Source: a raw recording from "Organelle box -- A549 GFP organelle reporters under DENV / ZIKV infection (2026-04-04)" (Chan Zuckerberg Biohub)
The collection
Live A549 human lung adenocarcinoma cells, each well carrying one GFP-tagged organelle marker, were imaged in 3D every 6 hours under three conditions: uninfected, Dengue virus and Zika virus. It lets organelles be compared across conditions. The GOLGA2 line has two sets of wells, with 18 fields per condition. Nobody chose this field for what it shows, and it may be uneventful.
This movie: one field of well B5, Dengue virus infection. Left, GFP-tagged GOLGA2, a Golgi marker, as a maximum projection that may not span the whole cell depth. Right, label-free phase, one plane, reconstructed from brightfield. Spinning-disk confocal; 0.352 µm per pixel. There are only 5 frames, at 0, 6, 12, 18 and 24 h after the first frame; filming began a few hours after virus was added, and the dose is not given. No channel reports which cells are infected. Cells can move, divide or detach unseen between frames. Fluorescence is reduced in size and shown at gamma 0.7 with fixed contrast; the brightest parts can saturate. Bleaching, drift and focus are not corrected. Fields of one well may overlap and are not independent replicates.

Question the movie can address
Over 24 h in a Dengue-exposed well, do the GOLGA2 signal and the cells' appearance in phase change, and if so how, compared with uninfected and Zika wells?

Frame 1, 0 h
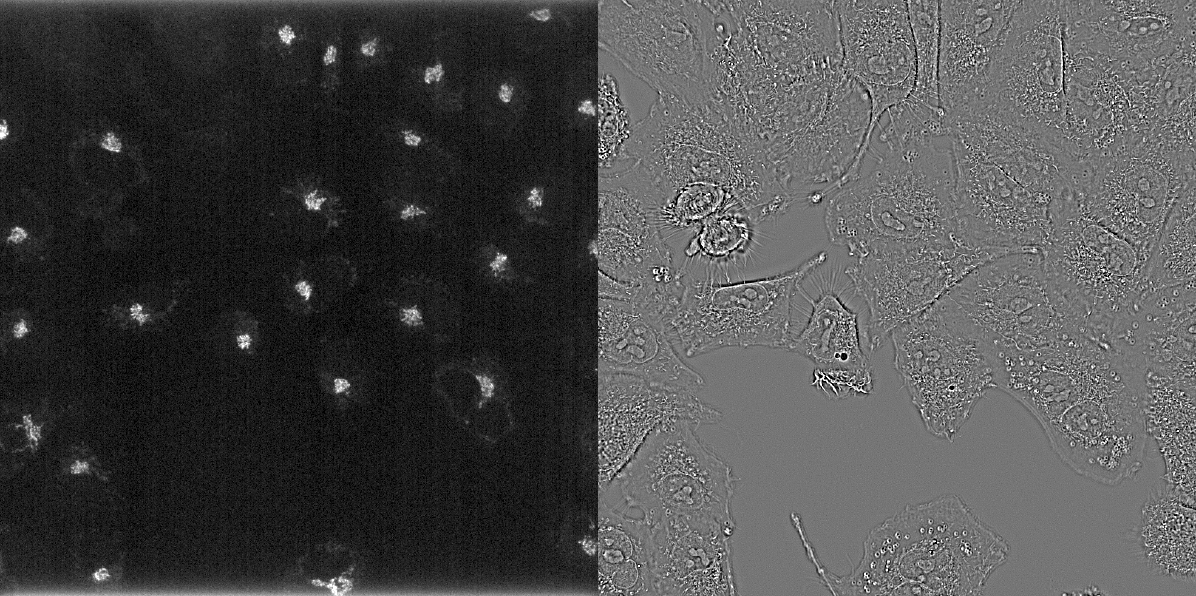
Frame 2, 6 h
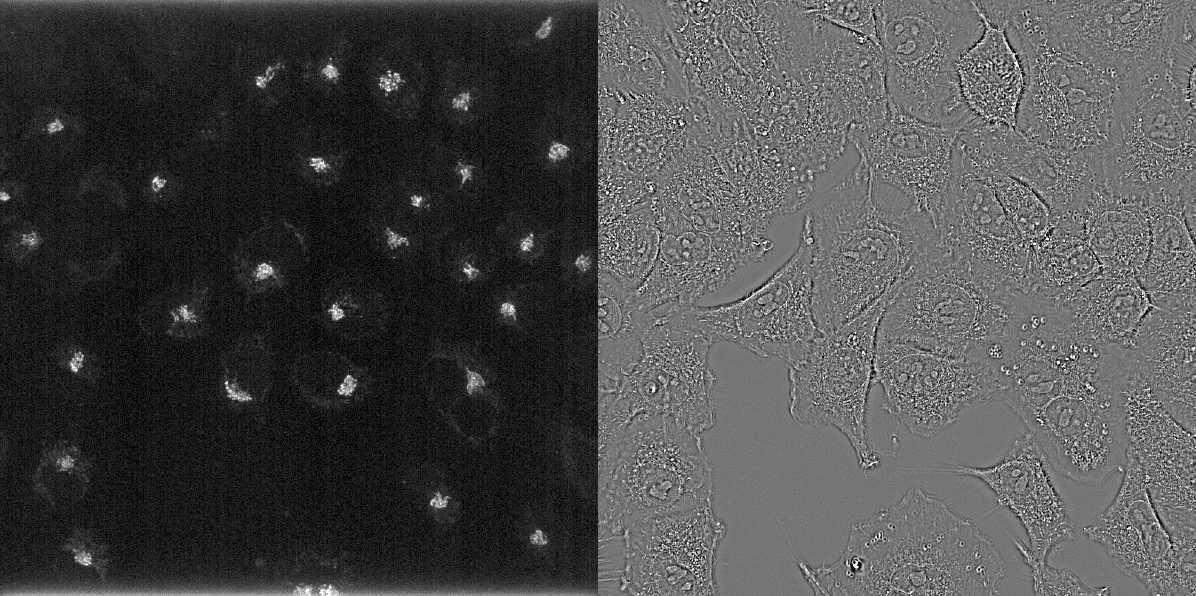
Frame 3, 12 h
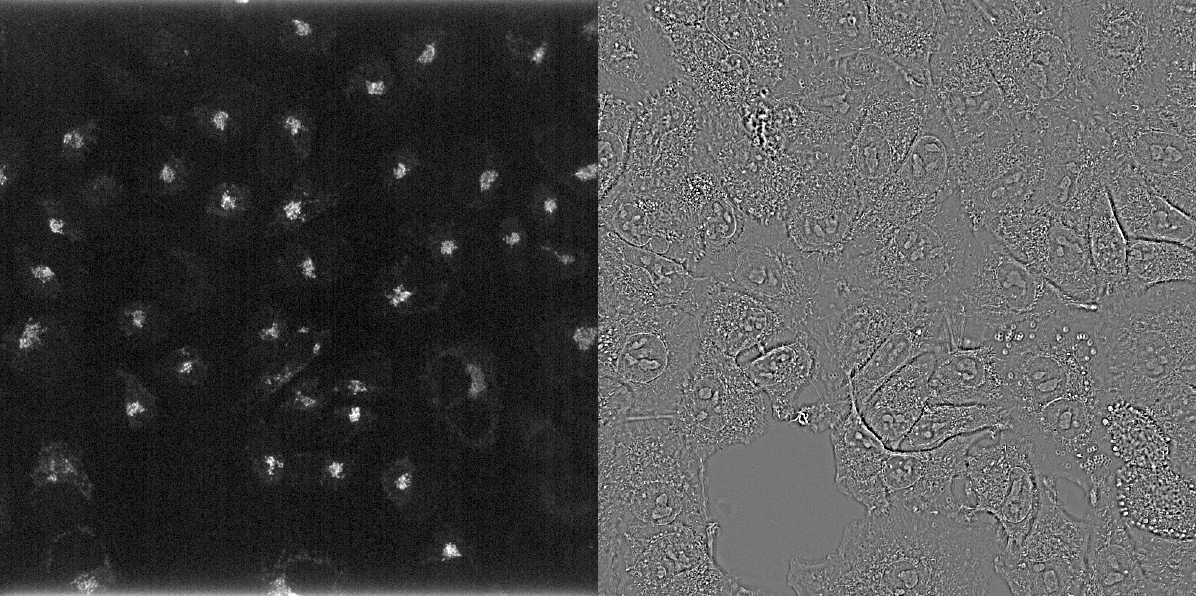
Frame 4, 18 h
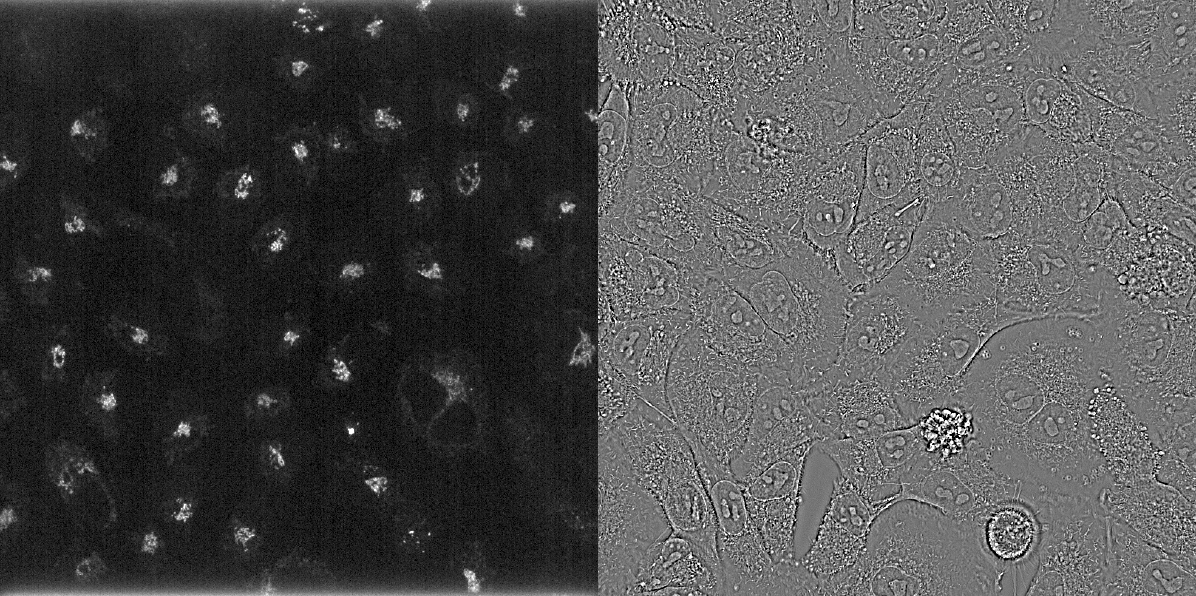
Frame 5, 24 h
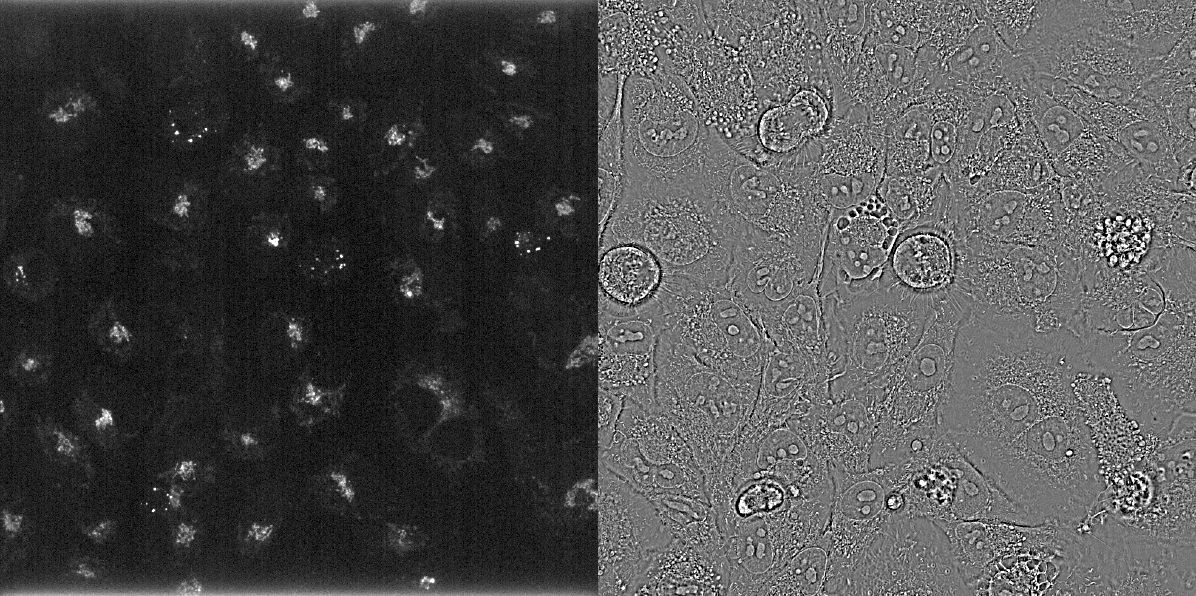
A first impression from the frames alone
GOLGA2 clusters loosen late without dispersing. Frames: compact convoluted clusters at 0 to 12 h become porous, irregular or divided by 18 and 24 h, yet stay beside the nucleus. The earlier measurement fell from a median fill of 0.87 (0 h) to 0.83, 0.76 and 0.72, and stayed at 0.83 to 0.86 in two uninfected fields. Inference: lateral links between stacks may weaken while dynein-dependent positioning survives, unlike mitotic or caspase-driven disassembly. Infection, crowding or general stress could cause this; infected cells are unmarked.

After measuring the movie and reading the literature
Golgi clusters open up late in dengue wells
After 24 hours of filming, 27 of 63 measured Golgi clusters in flat cells from three dengue-well fields were open and ragged, against 5 of 59 in two uninfected fields, yet most stayed gathered in one small area.

What cannot be shown comes first. No channel marks infection, cell-cycle stage, microtubules or the trans-Golgi, and each arm has two wells. So neither the virus in a given cell, nor weaker links between stacks, nor surviving dynein positioning, has been tested.

What is seen is a change of shape. In flat cells of the main field, median solidity of the Golgi cluster was 0.88, 0.87, 0.86, 0.85 and 0.77 from 0 to 24 h. Counting clusters below 0.7 as open, there were 8 of 71 at 0-12 h, 6 of 31 at 18 h and 5 of 18 at 24 h. The trend is real but late and modest here. The two other Dengue fields are stronger: 11 of 25 and 11 of 20 open at 24 h, from 8 of 72 and 10 of 74. Uninfected fields had 3 of 33 and 2 of 26. Pooled at 24 h, that is 27 of 63 against 5 of 59. Only 4 of 63 Dengue clusters exceeded a radius of 4 um, so "without dispersing" is broadly right, though distance to the nucleus was not measured.

Several results limit this. Among the most crowded cells Dengue and uninfected do not differ (10 of 21 and 3 of 10, p=0.6); the contrast lies in less crowded cells, 17 of 42 against 2 of 49. Crowding alone therefore does not make it, but may mask or add to it. The images are maximum projections that may miss cell depth, and clusters look sharper late only in virus wells. A focus difference between wells could have produced part of the solidity fall: after blurring to match, the main field rises to 0.839 with 3 of 18 open. All three Dengue fields still differ from uninfected in solidity and width. The widening itself is less secure in the main field (p=0.11 with a looser phase cut), and Dengue clusters were narrower than uninfected at 6 h. The Zika field is ambiguous (p=0.16 strict, 0.0096 loose). Signal loss and threshold choice do not explain the result, and the two B5 fields showed no large overlap.

The record reports no such result. The nearest paper opened, PMC8648732, shows GM130 dispersed by Dengue and Zika at 48 h in Vero, BHK-21 and mosquito cells; PMC8699624 shows a partial Golgi opening with Zika at 24 h in SNB19 cells. What remains new is only a graded, partial stage in live Dengue-exposed A549 cells. S/G2 spreading and bystander stress stay open. I call it a new case of a known kind. An antigen and DNA stain across all 54 fields, with focus and crowding matched, would decide it.

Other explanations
Crowding, about 15% as main cause and a likely contributor. For: uninfected clusters are also more open when crowded (3/10), where Dengue is no different; Dengue fields were more covered at 0 h (0.74-0.83 vs 0.57-0.59). Against: the difference is largest in uncrowded cells (7/12 vs 1/18).
Focus/sharpness or projection, about 12% as sole cause, likely part of the size. For: clusters sharpen late only in virus wells; matching sharpness by blur brings the main field to 0.839 (3/18 open), B5b 0.759, B2 0.829, against 0.874 unblurred uninfected. Against: all three still differ (p=0.0033, 3e-5, 0.0074) and so does Rg (p 0.002 or less).
S/G2 enrichment, about 15%: Golgi is compact in G1 and extends in S/G2. Untestable here.
Bystander or general stress response, about 25%, overlapping with the best explanation: blebbed cells are visible in the virus fields; infected cells unmarked.
Rounded, mitotic or dying cells: do not explain the flat-cell change. My earlier statement that they exaggerate the main field's fall is not supported: excluded cells at 24 h had median solidity 0.79, flat cells 0.766.
Low signal: <3%, noise test negative.

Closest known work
Nearest, PMC8648732 (opened): DENV and ZIKV in Vero, BHK-21 and C6/36; GM130 turns fuzzy and dispersed through the cytoplasm at 48 hpi; recombinant NS1 alone does it. Same: protein, viruses, direction. Differs: fixed, infection marked, full dispersal, no A549, no time course of shape.
PMC8699624 (opened): ZIKV in SNB19 at 24 hpi; GM130 goes from one contiguous unit to a more dispersed structure at the core and surface of the viroplasm. Same: partial opening at a similar time. Differs: Zika, glioma cells, fixed.
PMC7290758 (opened): uninfected RPE1, Golgi compact in G1 and extended in S/G2; a rival.
PMC13288479 (opened for Golgi, GM130 and giantin, no match): WNV/ZIKV aggresomes, A549.
Abstract only: PMC7925091, HCV Golgi fragmentation; PMC11627363, avian influenza Golgi swelling and fragmentation in A549.
Left as new: only the graded, partial stage in live Dengue-exposed A549 cells.

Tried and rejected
First flat-cell filter removed almost every cell and the script crashed; replaced.
Low signal rejected. Repeated frames: frame-to-frame correlation 0.31-0.51, none repeated.
Overlap of the two B5 fields: shift search gave peaks like unrelated fields (phase 7.8-8.2 vs 7.7-8.7), while a planted 198 px shared strip gave 241-265; no large overlap in the frames tested (1, 3, 5).
Going against my reading: crowded cells show no difference; blur shrinks the effect; main-field Rg p=0.11 with the looser cut; strict Zika test p=0.16; at 6 h, looser cuts, pooled Dengue Rg was below uninfected (1.90 vs 2.16 um, p=0.002-0.003), so part of the late Rg contrast reflects opposite starting trends, and uninfected B4 Rg fell (p=0.014); the median cluster is still one connected piece in most frames, so "divided" holds for a minority.
The phase filter drops about half of Dengue cells at 24 h (main keeps 18) and fewer uninfected ones, an uneven selection; the looser cut keeps more and agrees on solidity.
Per-cell tracking was not attempted.

